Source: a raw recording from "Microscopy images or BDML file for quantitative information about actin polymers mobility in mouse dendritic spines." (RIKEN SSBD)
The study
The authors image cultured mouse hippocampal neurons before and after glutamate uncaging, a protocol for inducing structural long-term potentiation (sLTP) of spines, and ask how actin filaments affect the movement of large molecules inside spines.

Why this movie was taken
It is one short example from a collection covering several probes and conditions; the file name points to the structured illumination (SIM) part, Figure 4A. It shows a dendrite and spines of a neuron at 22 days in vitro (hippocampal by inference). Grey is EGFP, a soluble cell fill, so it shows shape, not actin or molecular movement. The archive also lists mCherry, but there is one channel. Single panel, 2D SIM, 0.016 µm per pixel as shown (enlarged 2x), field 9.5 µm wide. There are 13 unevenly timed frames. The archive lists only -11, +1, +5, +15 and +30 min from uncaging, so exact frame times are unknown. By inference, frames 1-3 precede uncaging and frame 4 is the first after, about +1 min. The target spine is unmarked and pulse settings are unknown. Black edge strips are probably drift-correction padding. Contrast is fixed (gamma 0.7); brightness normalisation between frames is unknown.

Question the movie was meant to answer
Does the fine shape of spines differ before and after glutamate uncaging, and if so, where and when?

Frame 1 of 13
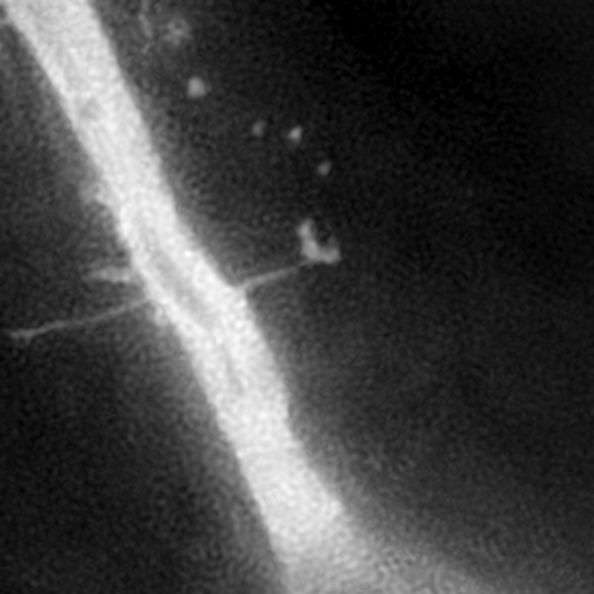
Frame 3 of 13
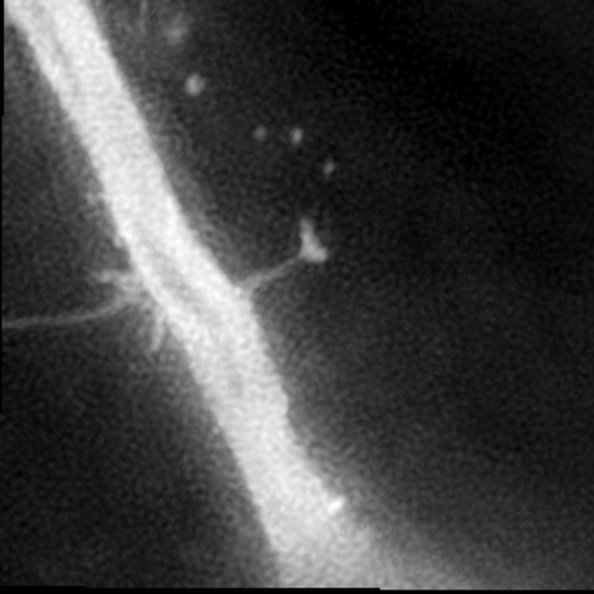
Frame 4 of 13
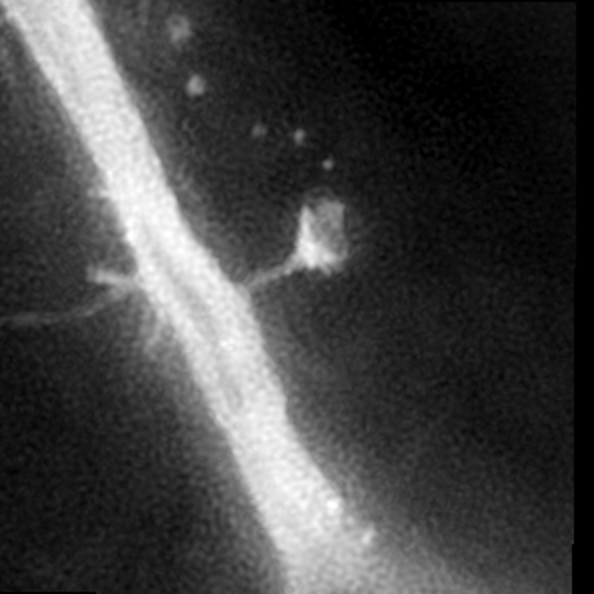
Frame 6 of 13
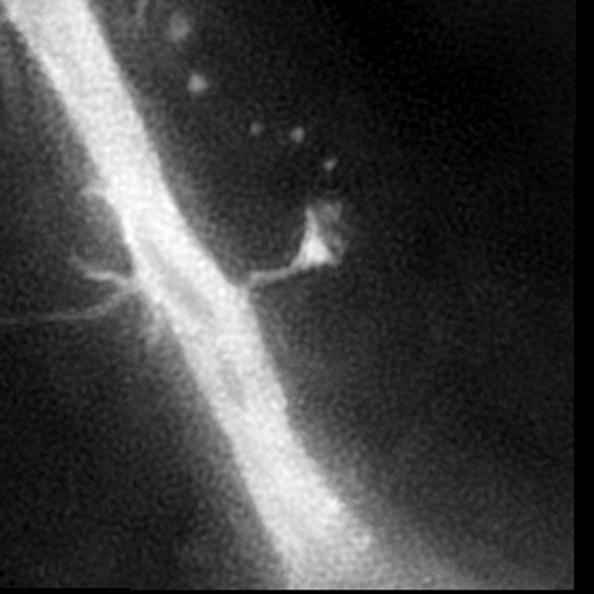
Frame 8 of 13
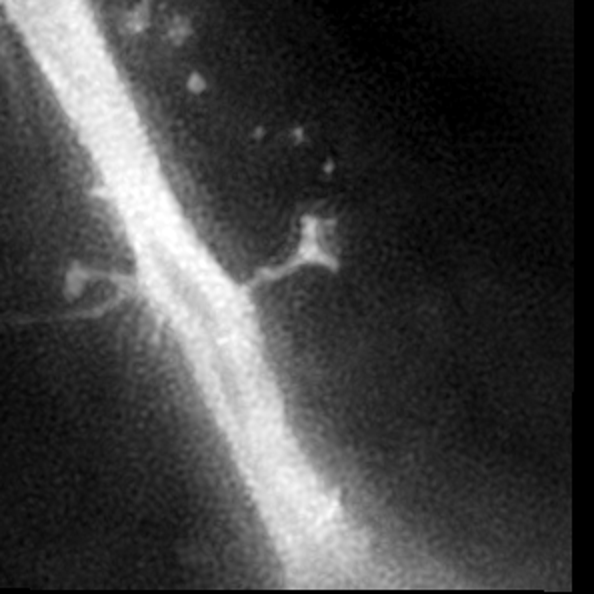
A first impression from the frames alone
Glutamate-associated enlargement takes the form of a thin pointed sheet. Between frames 3 and 4 the head spreads a dim veil with small points, beside a much brighter base and ridge, and the veil breaks into patches by frame 6. Spine enlargement is commonly summarised as head volume, which would hide a lamellipodium-like sheet. If the shape is real, much of the early area gain is a different compartment from the thickened base. Branched actin as the driver is inference, as EGFP shows only cytoplasm.

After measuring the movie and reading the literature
Stimulated spine briefly spreads a dim, cornered web
In the one spine filmed at high resolution, just after the presumed glutamate pulse the head roughly triples in outline, partly by filling its open notch with a dim web that fades within a few frames, although a single-plane movie cannot show whether the web is a thin sheet, the wall of a cup or slightly out of focus.

What could not be tested comes first: there is one spine at this resolution, one plane, no membrane or actin label and no unstimulated control. Sheet geometry, actin drive and dependence on glutamate are inference.

What is seen is clear. Before the presumed uncaging the head is a small L-shaped body, open on the upper right. In frame 4 its outline grows from about 0.36 to 1.20 square micrometres and total brightness rises about fivefold. The base thickens, with peak rising from about 125 to 229, and the open notch fills with a dimmer web, from about 7 to 80 in a fixed box. The web is a plateau with corners. It fades through frames 5-8, shows a gap in frame 6, and is gone from frame 9, leaving a Y- or V-shaped head. Drift, shaft, background and nearby spots are steady.

Is it thin? A rounded body inflated from the same outline would be 0.73-0.98 as bright in the notch as at the base in frame 4; the observed value is 0.37. The same model describes the head well before uncaging (correlation about 0.9) and less well afterwards (0.58-0.73). This favours something thinner than a rounded swelling. Against a flat sheet lying in focus, the veil's edge is blunter, mostly 128-288 nm, than the base's edge in the same frame, mostly 80-112 nm. A tapering web, a cup wall or a part out of focus would all do that. 'Dim' is also relative: the web is about 60-70% as bright as the unstimulated head's peak, and its patchiness is already there in frame 4.

The cup deserves weight. The head was concave where the web appeared, and 3D-SIM after uncaging found enlarged concave head surfaces in the same kind of neuron (PMC6427002). An untargeted protrusion also broadens and curls later, so spontaneous motility remains possible.

A similar dim spread appears in 1 of 3 other movies. In Fig3A the presumed target's peak halves while its half-maximum area triples for one frame; none of 8 other sites changes as strongly, though one faint site moves the same way. In the CaMKII and cofilin movies heads enlarge and brighten with no visible web, so the form is either not universal or unresolved there.

The source paper was not found; Figure 4A probably pictures this spine. Transient enlargement, concave heads and finger-like protrusions are published. I found no report of a transient web with its own time course, but key work was unreadable. A modest, real case of known early remodelling, with geometry unsettled.

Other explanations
These overlap with one another and with the thin-web reading, so they do not sum to one.
1. Cup-shaped head seen obliquely, its wall spanning the notch: about 35%. For: the head is L- or V-shaped and open on that side before and after; 3D-SIM with uncaging found enlarged concave head surfaces (PMC6427002). Against: that index stays raised for over an hour, this web is gone by frame 9.
2. Swelling partly out of focus: about 25%. For: single plane; veil edge blunter than base edge. Against: corners and plateau; a rounded in-focus body of that outline would be about twice as bright there.
3. Reconstruction artefact or movement during acquisition: about 7%. For: SIM texture is visible; a head moving between raw exposures could blur only itself. Against: the signal far exceeds the texture, lasts five frames and static spots are unchanged.
4. Spontaneous motility unrelated to glutamate: about 10%. For: an untargeted protrusion broadens and curls in frames 7-13; no unstimulated control. Against: this head is stable in frames 1-3 and jumps at frame 4.

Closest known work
Nearest, opened: PMC6427002. SIM with glutamate uncaging in cultured mouse hippocampal neurons; a large transient volume rise then a plateau, and enlarged concave head surfaces for over an hour. Same preparation and method family; differs in using 3D meshes, and the passages read do not describe a dim transient web. Left as new: only the web's shape and its own short time course, in one spine.
PMC9895827, review, opened: spinules after two-photon uncaging peaking at 4 min (Ueda and Hayashi 2013), finger-like head protrusions (Chazeau 2014). Similar early timing; finger-like, not web-like.
PMC3656002, opened: filopodia-like spine head protrusions after chemical LTP, lasting at least 40 min. Different shape and duration.
PMC12658306, opened: Rac1 photoactivation enlarges spines; unintended activation by the imaging laser gave ectopic lamellipodia. A possible driver; not glutamate.
PMC4282554 (Chazeau 2014): not in the open collection, unread.
PMC6123351, review, opened: actin network proposed to become fluid in the initial phase; passages read do not mention a sheet.

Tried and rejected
First area measurement used a box that cut off the top of the head; replaced by checks. A fixed brightness cut between veil and base mixed blur halos with the veil; replaced by a fixed position box. Dim-area share is weak evidence: pixels under half of peak are 69% of area in frame 4 but already 53-58% before. Base-edge rows in a check that run into the neck (176-384 nm) were set aside, not counted. No absolute thickness is claimed. First Fig3A measurement included dendrite signal; redone in checks.
Could processing make it? The main movie is described as 2D SIM, not a projection, but reconstruction, 2x enlargement and drift correction are in it: they add texture and cannot easily make a five-frame plateau on one head. Its frames are an excerpt at unknown times, so decay rates are not given. Fig3A frames are smoothed maximum projections, where a head dims without losing volume if it flattens or spreads, and one that moved during the stack could look similar.

